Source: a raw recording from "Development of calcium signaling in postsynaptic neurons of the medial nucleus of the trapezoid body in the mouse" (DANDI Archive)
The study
The authors image calcium in neurons of the medial nucleus of the trapezoid body (MNTB), an auditory brainstem relay whose neurons are each driven by a giant glutamatergic synapse, the calyx of Held. Brainstem slices come from mice aged one day to three weeks, spanning hearing onset at about day 12; receptor agonists or trains of electrical stimuli are given.

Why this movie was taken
It is one of many recordings collected to compare calcium signalling through different transmitter receptors across ages. Here NMDA, an agonist of NMDA-type glutamate receptors, is applied to an MNTB slice from a female mouse at postnatal day 7. Widefield fluorescence of GCaMP, brighter when calcium rises; GCaMP version and genotype not given. Left: fluorescence at fixed contrast, not bleach-corrected. Right: change from each pixel's level in the first 40 s, with smoothing and a rough linear bleaching correction; black is -12.5%, dark grey none, white +37.5%. 199 frames, about 3 s apart, 0 to 594.3 s; pixels binned 3x3. No motion correction: paired light and dark edges suggest movement, slowly darkening cells may be bleaching, and bands or uniform shifts may be optical. Drug times, dose and scale are not recorded; the picture may be rotated or mirrored.

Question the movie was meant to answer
Does calcium in MNTB neurons at this age change when NMDA is applied, and if so in which cells, when and for how long?

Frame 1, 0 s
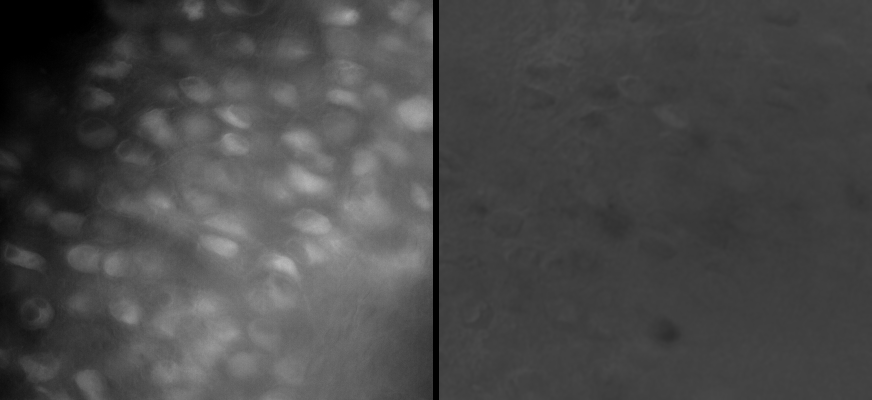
The MNTB neurons here are principal cells at postnatal day 7, before hearing onset, packed as round to oval somata. In the normal circuit a calyx of Held envelops each soma and releases glutamate onto it. AMPA receptors carry the fast current, while NMDA receptors add a slower one that admits calcium once depolarization relieves their magnesium block. How these NMDA currents mature is disputed: some work reports a decline, other work that they are maintained but become faster (both cited in PMC5541344). Bath NMDA bypasses release and asks which cells carry functional receptors; in rat pups of this age the calyx carries some too (PMC5541344). A GCaMP rise could combine entry through the receptors, voltage-gated calcium channels opened by depolarization, and release from stores; the signal alone cannot separate these.

At present the population looks quiet. Many somata show resting GCaMP fluorescence, several as rings around a darker nucleus, as expected if the indicator is mostly cytoplasmic; brightness also depends on expression and depth, so brighter cells need not hold more calcium. The change map is nearly flat, partly because this frame belongs to its own baseline. One soma-sized spot lies below its 40 s average, perhaps because that cell has a spontaneous calcium rise later in the baseline. The streaked, cell-poor region beside the somata is probably fibre tracts.

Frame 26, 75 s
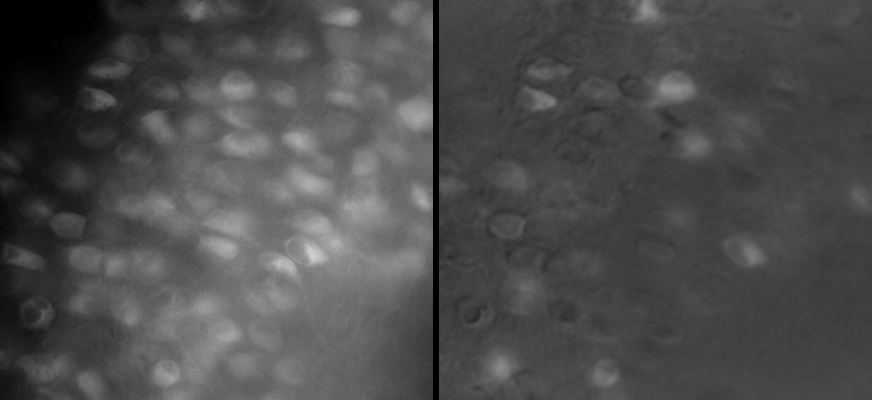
Individual MNTB neurons are raising their calcium one after another, rather than the population switching on together. One soma shows a small, brief rise peaking near 30 s. Two well-separated somata then brighten by about 36 s. Several more follow by 51 s, and by 75 s roughly ten of the many visible cells have responded, including two late ones, with peaks of about 7 to 14% above rest. Most are still climbing or holding, while both of the earliest have already begun to fall back.

The soma-sized, scattered rises point to calcium entering particular neurons. Spontaneous activity or the first NMDA reaching the most sensitive cells could drive them, and without a drug time the movie cannot decide; the small rise within the baseline shows that single cells can act before any general response. Staggered onsets with no clear sweep across the tissue could reflect differences in depth, receptor number and resting potential. Magnesium block would make each cell's onset threshold-like, because depolarization unblocks more receptors. The early declines may mean receptor inactivation or calcium clearance. Most neurons show no clear rise yet; paired edges around some show that the tissue is already moving, perhaps by early swelling.

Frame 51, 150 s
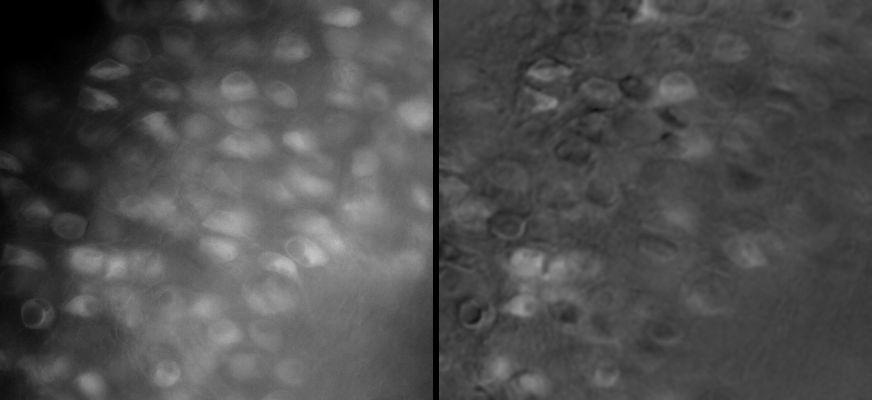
MNTB neurons are still being recruited a few at a time, while most earlier responders hold their calcium rather than recover. One neuron in the cell group farthest from the fibre-rich region jumps by 99 s, and another beside it follows by 99 to 114 s. Two or three adjoining somata near the first then climb from about 126 s and are still high at 150 s. Of the ten cells bright at 75 s, only the two earliest have lost more than half of their rise. Most others keep roughly three quarters or more of it, so in them influx and clearance have nearly balanced for over a minute; in the two that faded, extrusion or uptake has outpaced a waning influx.

The two kinds of time course argue against one brief shared pulse of drug, and could mean sustained depolarization in most cells and a transient bout of activity in the two. The late cluster could reflect slower drug access or local potassium or glutamate build-up; chance is also possible with so few cells. Many other neurons show no clear rise, and some darken. Strengthening paired edges indicate tissue movement or swelling, so rims and dark interiors are not reliable evidence of calcium change.

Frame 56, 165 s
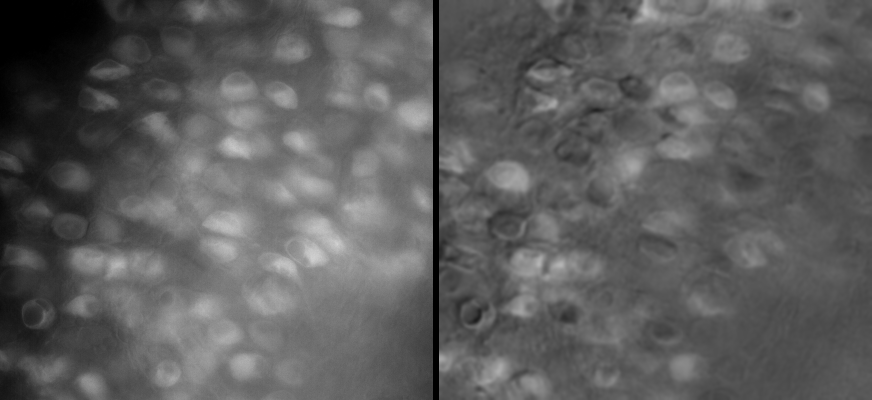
Recruitment of MNTB neurons has sped up sharply. About ten somata raise calcium within roughly 10 s, about as many as responded in the whole first 75 s. The first begin by 156 s and others join at 159 to 162 s. One soma on the side away from the fibre-rich region, faint at 150 s, is among the strongest by 165 s. It is one of the two earliest responders, which rose at 36 s, had largely recovered by about 100 s, and now rises again, already higher than before. Its receptors and calcium entry were therefore not lastingly inactivated by the first rise. It brightens as a filled oval, which supports a real calcium rise over movement.

These cells are scattered, with no clear sweep. A shared drive, probably NMDA reaching effective concentration through the slice, fits better than spread from neighbour to neighbour; released glutamate or potassium could add to it. In other slices given NMDA in this study the general rise also starts at about 150 to 165 s, which supports a drug arriving around now and makes the earlier, sparse rises more likely spontaneous. The adjoining somata that rose from about 126 s stand out less only because their surroundings now brighten; their own signal holds or climbs. That general brightening could be out-of-focus cells or an optical shift.

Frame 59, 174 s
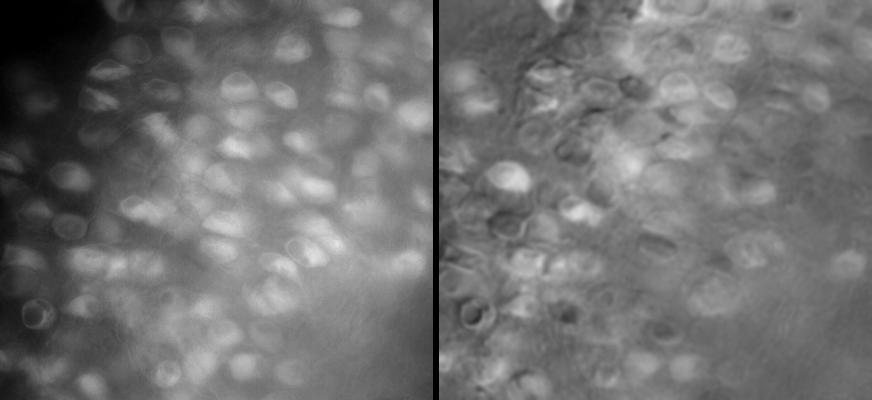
Recruitment is spreading through the MNTB population, with new neurons joining every few seconds while most of those that rose just before stay high. One soma in the middle of the cell group begins to climb at 168 s and is among the strongest by 171 s. Two cells at the dim margin and another nearer the fibre-rich region follow by 171 s, and one beside that region is clear by 174 s. Near-simultaneous onsets on opposite sides of the nucleus strengthen the case for a shared drive, probably rising NMDA, over spread from neighbour to neighbour. The steep single-cell rises fit depolarization relieving magnesium block and perhaps opening voltage-gated calcium channels.

Calcium-dependent fluorescence probably also rises out of focus: the general brightening is strongest as a growing haze among the central somata, favouring deeper cells or neuropil there. The weaker lightening over the fibres could be scattered light. Several somata still show no clear rise.

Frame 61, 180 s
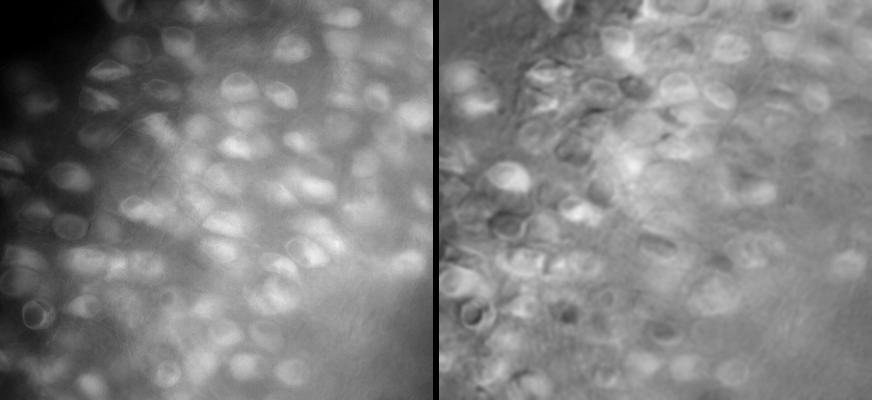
NMDA, the likely drive, is still recruiting MNTB neurons at both margins of the cell group, and earlier responders mostly hold their calcium high. One soma on the side far from the fibres, which had shown only a small, brief rise near 45 s, starts to brighten clearly by 177 s and is strong by 180 s. Another at the dim margin climbs over the same 6 s, as does a cell beside the fibre-rich region. That last cell lies next to two that rose earlier, so local potassium or glutamate could have helped it, but the matching onsets far away still favour a shared drive. The sustained signals suggest influx is keeping pace with clearance, as in most of the early responders; the cell with the brief first rise shows that one neuron can give both a transient and a strong response.

The background also lightens, steadily at each step since about 171 s, between the somata and over the fibres. Deeper neurons and neuropil probably contribute, but so broad a change could also be scattered light or an optical shift, so it cannot show that fibres respond. Several somata remain darker than their surroundings; most of these were bright at rest, so added haze can make a cell look unresponsive.

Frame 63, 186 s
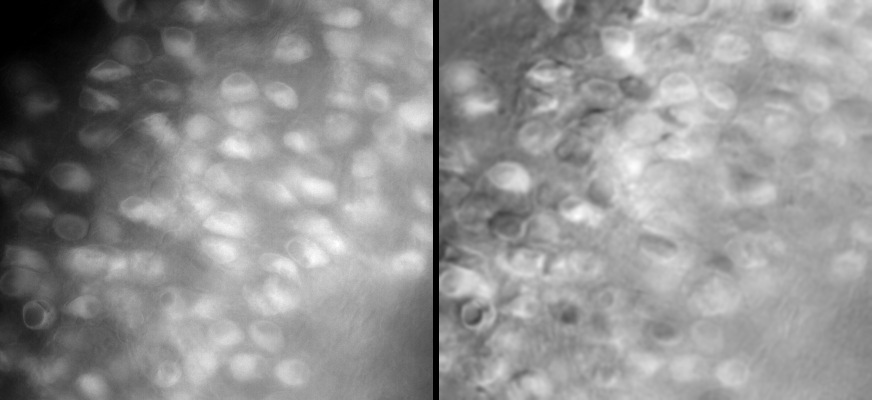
MNTB neurons on the side opposite the dim margin are joining in larger numbers, where until now only scattered cells had responded. Two neighbouring somata there lighten from about 177 s and stand out more by 186 s, while another beside the fibre-rich region, faint at 180 s, fills in over the same 6 s. These somata stand out less from their surroundings than the strongest earlier responders, but that is because the tissue around them is brightening just as fast; their total signal is already about 26 to 27% above rest. Late recruitment here fits NMDA reaching these cells more slowly or their needing more depolarization to relieve magnesium block.

The tissue between the somata lightens at every step, more on this side and over the fibres than at the dim margin, where a fixed camera background makes percentage changes look smaller. Deeper neurons and dendrites probably contribute, but the smooth spread also fits scattered light or an optical shift, so I count only rises confined to a soma. Several somata remain darker than their surroundings, so their own response cannot be judged.

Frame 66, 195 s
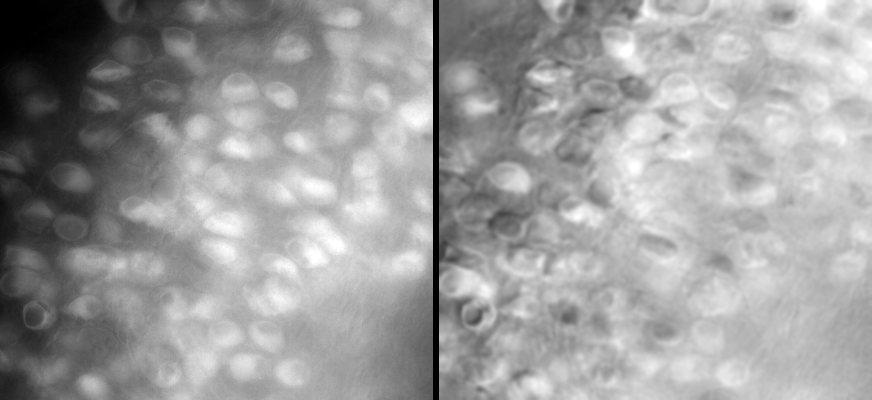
Calcium is still rising in MNTB neurons on the side opposite the dim margin, while responders near that margin have mostly levelled off and hold. The clearest new rise is in a soma toward the far corner of that side, away from the fibres, which is faint at 186 s and climbs through 195 s. A neighbour nearer the middle strengthens over the same 9 s, mainly as a crescent along one edge. That could be cytoplasm around a nucleus, but movement could also make it.

Beneath the scattered onsets of single cells there is a graded delay. The tissue-wide signal rose fastest at 168 to 174 s near the margin and in the centre, but at 180 to 186 s on this side and over the fibres. A lag of roughly ten seconds fits slower NMDA access or a higher threshold here. The haze between these somata rises along with them, so deeper neurons and dendrites probably add to it. Because it also lightens over the fibres, an optical contribution remains possible. Several somata stay darker than this haze, so they show no detectable rise of their own, although out-of-focus light could hide a small one.

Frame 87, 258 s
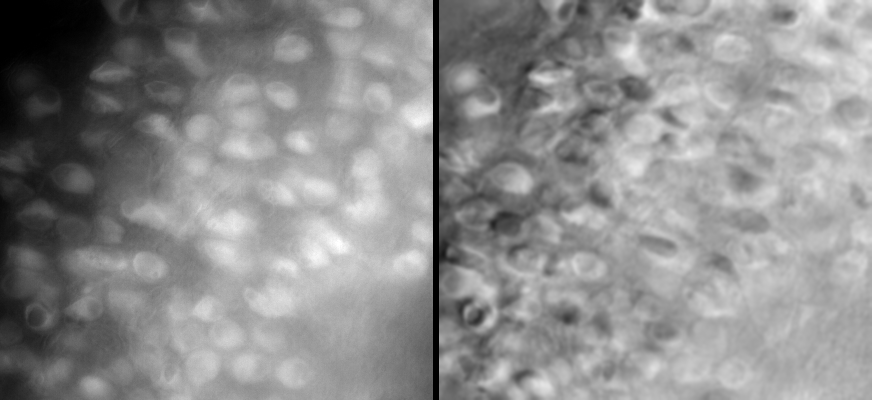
The MNTB population has passed its peak, and calcium is now falling across most responders together. The signal crests at about 204 s in nearly all of the cell group and several seconds later over the fibres, so the delay seen during recruitment has almost vanished at the top. By 258 s the slice has lost only about a fifth to a quarter of its rise, so most cells still hold a large signal. The decline is gradual and lacks the abrupt, cell-by-cell timing of recruitment. That fits a shared waning drive, such as NMDA washout or receptor desensitization, with extrusion and uptake only slightly outpacing a continuing influx. One soma near the dim margin, an early responder that rose twice, still stands well above its surroundings, so recovery differs between cells, perhaps through longer influx or slower clearance.

The haze over the fibres falls too, so part of the shared decline could be optical. Some somata sharpen into rings while others blur, indicating that the tissue is shifting in depth, perhaps by swelling; new rims and deepening dark patches are therefore not firm evidence of calcium change. I see no convincing new recruitment.

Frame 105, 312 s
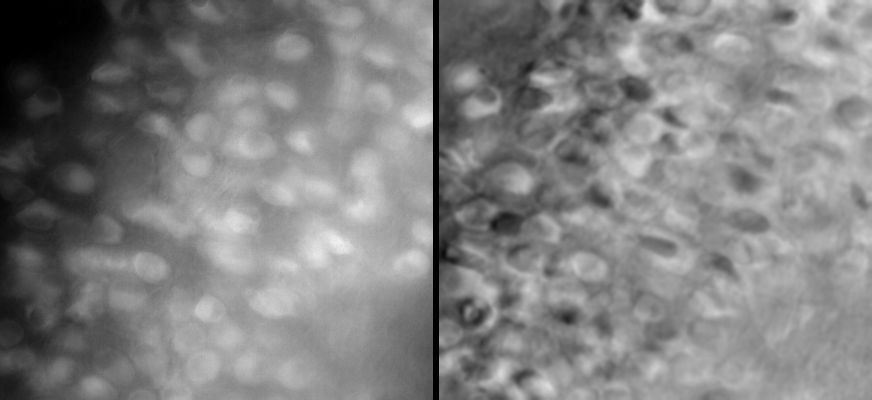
MNTB neurons keep clearing calcium slowly, with no convincing new recruitment. From 258 to 312 s most responders and the haze between them dim in small, steady steps, far more gradually than the rise of 156 to 195 s, and at 312 s the slice still holds over 60% of its peak rise. Such a tail probably reflects NMDA leaving the slice slowly and residual influx being only just outpaced by pumps, exchangers and mitochondria; GCaMP's own off-kinetics are too fast to account for it. The soma near the dim margin that held its signal at 258 s is now fading too, though it still stands clear of its surroundings, so its recovery is delayed rather than absent.

Many somata that were bright at rest, including early responders, are turning into dark ovals against the haze. They have therefore not simply failed to respond: loss of focus on a bright cell, or bleaching, explains the darkening, and it does not show calcium falling below rest. Some somata sharpen while others blur, so the tissue is still shifting in depth, perhaps from swelling, and complete recovery cannot be judged cell by cell.

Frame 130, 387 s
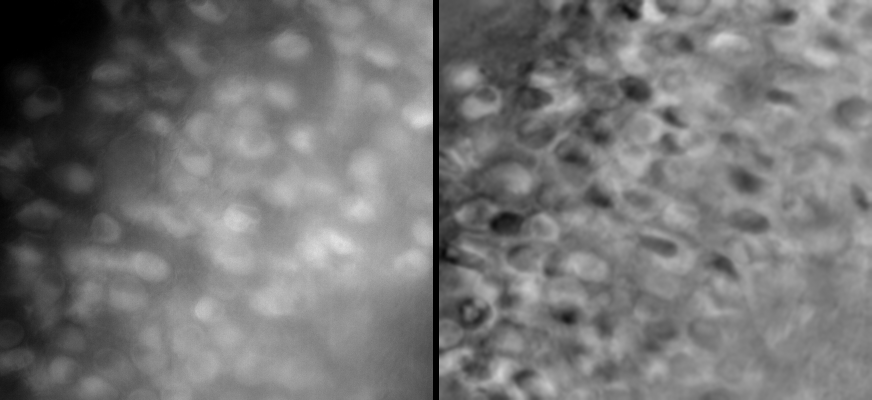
MNTB neurons are still in the slow recovery phase, with no clear new recruitment. From 312 to 387 s, responders on the fibre-rich side and the haze around them fade by small, similar steps, yet the slice keeps about half of its peak rise, so calcium is only half-way recovered some three minutes after the peak. The fall has also slowed, to about 2.5% of resting fluorescence per minute from nearly 4 over the preceding minute. Slow NMDA washout with calcium extrusion working against lingering influx probably explains this, though an optical drift could add to it. The slow responder near the dim margin weakens further but remains above baseline, as do a few others there, so recovery is still uneven.

The ovals near the fibres darken further against the haze. Their own signal is now close to its starting level while the tissue around them is still well above it, as expected when a bright soma drifts out of focus or bleaches. The edge patterns persist as calcium falls, and some somata still sharpen while others blur. The tissue has therefore not returned to its original depth, whether through lasting swelling or simple drift.

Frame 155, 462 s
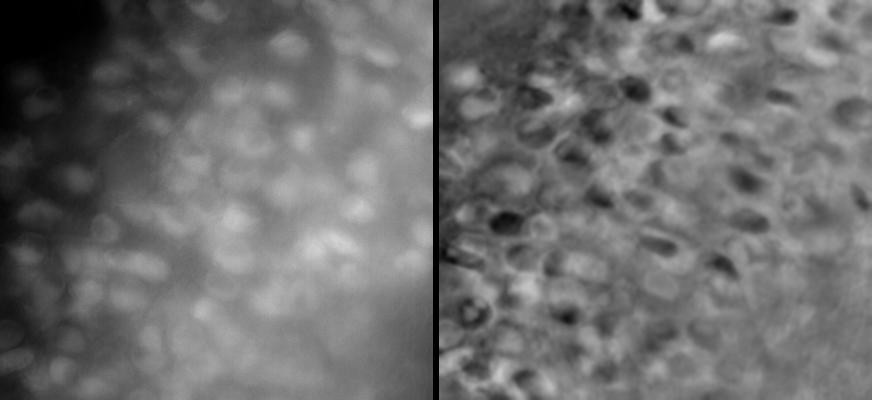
MNTB neurons stay in the slow tail of recovery, and none shows a convincing new rise. From 387 to 462 s the fibre-rich side keeps dimming by a little under 2% of resting fluorescence per minute, and about 40% of the slice-wide peak rise remains. If that signal is calcium, the load is far from cleared, and lingering NMDA or continued influx must be holding it up; a slow optical change could contribute. The slow responders near the dim margin weaken further, and a few remain above their starting level, which displacement could also produce.

One soma-sized patch among the cells near that margin stands out more and more, as it has gradually since about 260 s. Its own brightness hardly changes while its surroundings fade. Nearby somata lose their sharp rims, including a central cell that showed a clear outline at 387 s. A depth shift therefore explains the patch at least as well as late calcium entry, and the tissue is still moving minutes after the peak. The dark ovals near the fibres, formerly bright somata, keep their shape and darken only slightly, which fits slow bleaching or displacement better than active calcium change.

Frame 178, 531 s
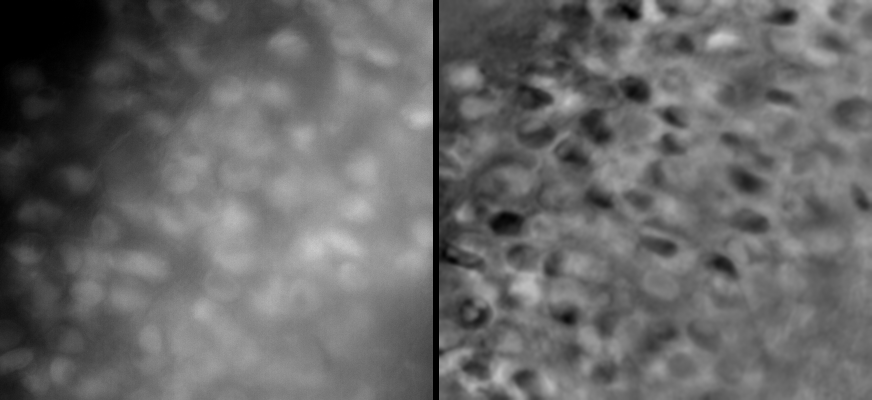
MNTB neurons are still recovering slowly: from 462 to 531 s none shows a convincing new calcium rise, and the slice dims at about 1.5% of resting fluorescence per minute, scarcely slower than before. The tissue on the side opposite the dim margin darkens almost evenly, somata and haze together, yet about a third of the peak rise remains. That could be the last calcium being cleared against lingering NMDA, but bleaching or optical drift would look the same, so this small fall no longer measures recovery well.

A few soma-sized patches near the dim margin stay above their starting level with little further decay while the tissue around them fades. That difference fits displacement at least as well as sustained calcium. Nearby, one outlined soma loses its rim and another ring fills in, which points to continued slow movement in depth. The dark ovals near the fibres, most of them somata that were bright at rest, keep their shape and deepen only marginally, again without evidence of active calcium change.

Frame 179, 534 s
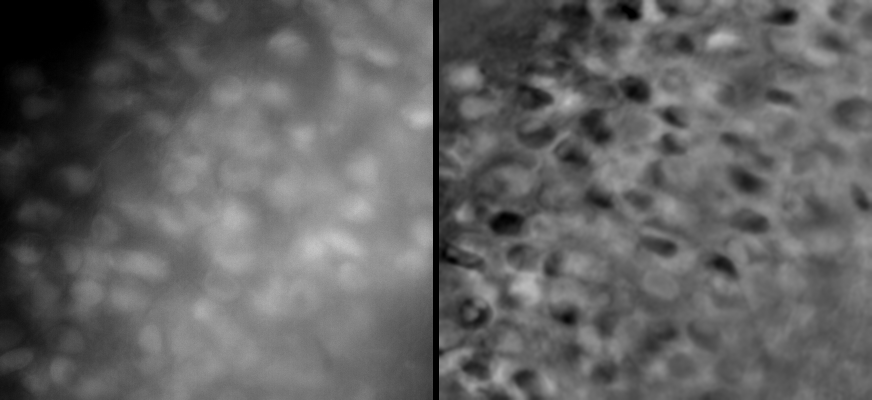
MNTB neurons show no detectable calcium change of their own over these 3 s. The whole picture darkens by about 1%, most along two opposite edges, and the nearly cell-free corner darkens as well, so this is a change of light rather than calcium leaving cells. Against that shift the somata along the dim margin, including the elongated bright one and its neighbours, keep the same shape and contrast, and no cell begins a new rise. The patches still above their starting level and the darkened ovals near the fibres also persist.

During recruitment, an interval this short was enough for individual neurons to climb visibly. Their stillness now argues against continuing fast, cell-by-cell activation. It cannot tell a lasting calcium elevation from displaced tissue, because both would look constant over 3 s, and the slow fall of the past minutes would be too small to see in one step.

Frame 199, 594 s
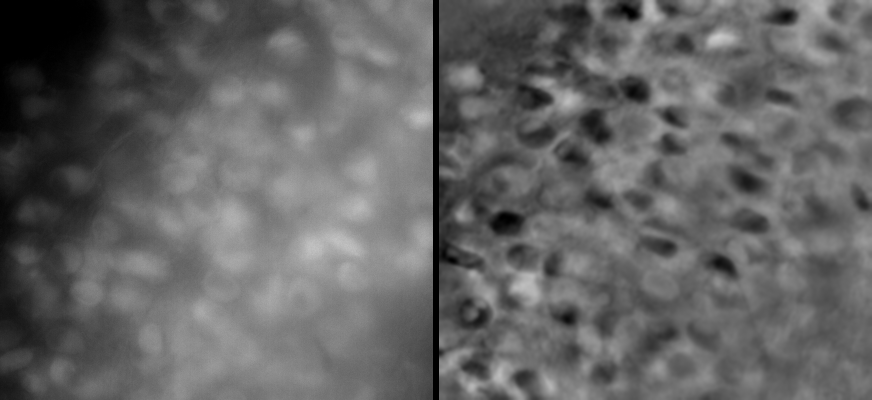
MNTB neurons show no new calcium rise to the end of the recording, and the slow fall has almost stopped, at about 0.7% of resting fluorescence per minute. The slice as a whole ends roughly 7% above its starting level, near a third of its peak rise. The fall is smooth and shared by somata and haze, so bleaching could explain it as well as the last calcium being cleared. The remaining elevation could be calcium held up by lingering NMDA or an optical offset. Bright patches near the dim margin and dark ovals nearer the fibres barely change over this minute, which favours lasting displacement, though a small sustained calcium elevation remains possible in the bright cells.

The movie therefore supports a calcium rise in many, but not demonstrably all, neurons: sparse from about 30 to 36 s, widespread from 156 to 195 s, then decaying over minutes without full recovery. Functional NMDA receptors at this age probably drive the main wave, but without drug timing or an antagonist, their contribution cannot be separated from network activity or voltage-gated calcium entry.

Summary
MNTB neurons normally receive glutamate from a calyx of Held. Bath NMDA bypasses release: depolarization relieves magnesium block, and calcium can enter through NMDA receptors and voltage-gated channels. Here the neurons were mostly quiet at first. A few raised calcium one at a time from about 30 to 36 s, roughly ten by 75 s. The two earliest lost over half of their rise by 150 s, but most others held theirs. From 156 s recruitment accelerated, with scattered cells joining within seconds of each other; one of the two earliest cells rose again, higher than before. The side opposite the dim margin followed some ten seconds later. The signal crested near 204 s and decayed slowly: about 80% of the rise remained at 258 s, half at 387 s and a third at the end, probably as NMDA washed out or receptors desensitized while pumps and exchangers worked against residual influx. Cells went in and out of focus throughout, so the slice moved, perhaps through swelling. The late dark ovals largely match somata that were bright at rest, including some early responders, so they probably mark lost focus and bleaching rather than absent responses.

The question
Partly. Many neurons at P7 show a calcium rise: compare 0 s with 174 and 195 s. Onsets are sparse from about 30 to 36 s and widespread from 156 to 195 s; decline begins after 204 s, with half of the slice-wide signal left at 387 s and no full return by 594 s. Responders lie throughout the cell group. Fast, soma-filling rises are the best evidence, because focus and haze changed too. The fraction responding, the true non-responders and full recovery cannot be determined: at 462 and 594 s many cells are no longer in their original focus. Other NMDA slices in this study (another at P7 with a clear rise, one harder to read because of movement, and one at P14) also start their general rise at about 150 to 165 s, which supports NMDA as the cause of the main wave, but without drug timing or an antagonist this is unproven.

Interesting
1. Recruitment had two phases: sparse, mostly sustained rises, then a dense wave. At least one cell took part in both. The first could be spontaneous activity or low-threshold cells, the second NMDA reaching threshold. The timing is fairly certain, the cause is not. Test with logged drug times, a longer baseline, tetrodotoxin, APV and low magnesium.

2. The wave was graded across the slice: its half-rise came at about 174 s near the dim margin, 180 s opposite it and 183 s over the fibres, although single cells departed from this order. This could reflect slower drug access or graded receptor expression or excitability along the tonotopic axis. The lag is fairly certain, its cause is not, since haze and scattered light contribute. Test by marking slice orientation, reversing flow, and puffing NMDA onto individual cells.

3. Tissue displacement began before the wave, sideways movement quickened during it, and focus worsened to the end although the sideways shift had largely reversed. Sodium, chloride and water entry could swell neurons lastingly; drift or a flow change is equally plausible, and the early start favours some drift. Confidence in displacement is high, in swelling low. Test with z-stacks and a calcium-independent volume marker, vehicle and APV controls, and chloride removal.

